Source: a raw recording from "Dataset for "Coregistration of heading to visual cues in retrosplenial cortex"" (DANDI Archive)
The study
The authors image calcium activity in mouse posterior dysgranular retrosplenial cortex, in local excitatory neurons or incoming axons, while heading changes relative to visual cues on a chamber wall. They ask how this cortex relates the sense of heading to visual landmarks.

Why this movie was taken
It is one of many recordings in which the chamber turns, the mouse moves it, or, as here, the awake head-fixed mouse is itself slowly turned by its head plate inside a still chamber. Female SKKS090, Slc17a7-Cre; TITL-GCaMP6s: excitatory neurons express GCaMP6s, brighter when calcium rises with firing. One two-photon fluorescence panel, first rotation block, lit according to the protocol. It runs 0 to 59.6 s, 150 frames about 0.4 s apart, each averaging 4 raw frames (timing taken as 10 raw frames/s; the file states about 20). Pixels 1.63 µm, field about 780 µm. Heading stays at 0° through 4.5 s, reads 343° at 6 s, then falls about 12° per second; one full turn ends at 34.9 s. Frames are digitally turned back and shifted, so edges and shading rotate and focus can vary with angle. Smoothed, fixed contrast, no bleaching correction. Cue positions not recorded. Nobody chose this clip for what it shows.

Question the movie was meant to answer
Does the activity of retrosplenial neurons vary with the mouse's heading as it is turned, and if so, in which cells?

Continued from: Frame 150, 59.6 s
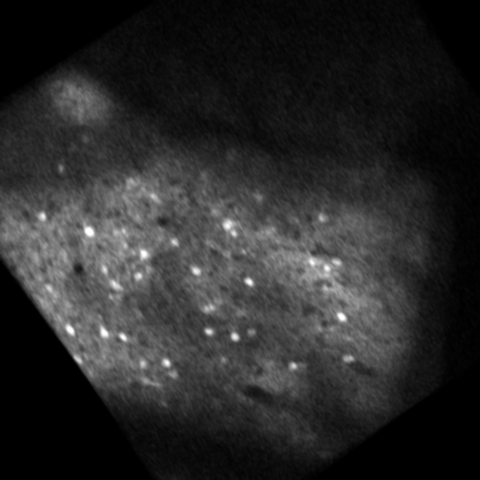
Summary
Excitatory neurons of retrosplenial cortex receive heading and visual input. When they fire, calcium enters and GCaMP6s brightens the soma, then fades over a second or more. At rest (0–4.5 s) few cells were bright, and one peaked at 3.6 s before any turning. Once the mouse was turned, the visible set changed continually. Many cells stood out by 13.6 s, and most then dimmed together from 15.2 s, to about half in 2 s. The first turn ended at 34.9 s; the clip ends at 59.6 s, during the second, near 57°.

Depth movement probably drove most exchanges: close neighbours replaced one another (21–23, 26, 51 s), dendrite-like processes came and went, and vessel-like gaps changed shape. The bright-cell pattern lost most of its similarity within 10 s (correlation 0.13), but kept it (0.77) when only the chamber turned around this same mouse, and here the fine neuropil texture changed along with the cells. Single-step brightening at 14.0, 48.4 and 51.2 s reached even the dark band, so it was not neuronal calcium. A few slower changes in steadier tissue fit firing better: a lower-cluster neuron rising over 16.8–19.6 s, two void-side neurons fading over 31.2–33.2 s, and two others brightening at 47.2–48.0 s. A few cells stayed bright across wide angles, through sustained firing or high baseline fluorescence.

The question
The movie answers this only partly. Neuronal signals vary with angle, but I cannot show that heading tunes their firing, or name a tuned cell. No candidate repeats its onset. The void-side neurons appeared at about 209–204° on the second turn (47.6–48.0 s), yet similarly placed cells were already near the display's limit from about 258° on the first. They faded near 170° both times, but the tissue texture changed then too. The lower-cluster spot was bright at similar headings on both turns, but rose only on the first. The void-side pair that faded at 36–19° was not tested again. Comparing moments with equally similar texture across turns, matching headings gave no more similar bright cells than headings 20–70° apart, so depth accounts for most of the repetition. Other work finds that shifts of a few micrometres in depth can change apparent activity (PMC7318612). One full turn and a partial second, with no structural reference or cue positions, cannot separate heading from focus, landmarks or turning itself.

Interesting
1. Two neurons below the void stay bright at 44.4–50 s but do not stand out at 18.4 s. At 18.4 and 48.4 s the headings (192° and 199°) and the neuropil texture are nearly the same, yet the bright cells mostly differ. Firing may depend on arousal or history rather than heading. Confidence is low to moderate, because the pair arrives and leaves while the plane moves. Test with many turns, pupil tracking and depth matched to a structural label.

2. Near 0°, different cells are bright while the mouse is still (0 s) and turning (34.8–35.6 s). Focus is the likelier cause, since the texture differs too. Turning itself could contribute: many retrosplenial neurons in head-fixed mice follow the velocity of passive rotation, even in the dark (PMC8823706). Confidence is low. Test by stopping the mouse at matched headings, and turning it in light and darkness at several speeds.

3. Void-side neuropil is roughly twice as bright at 18.4 and 47.2 s as at 0 s, and clearly brighter than at 35.6 s, while many soma-sized gaps stay dark. Input could rise without recruiting most cells, but rotating illumination is likelier. Confidence is low. Test with calcium-insensitive fluorescence, axonal GCaMP, and nuclear and inhibitory-cell labels to identify the gaps.

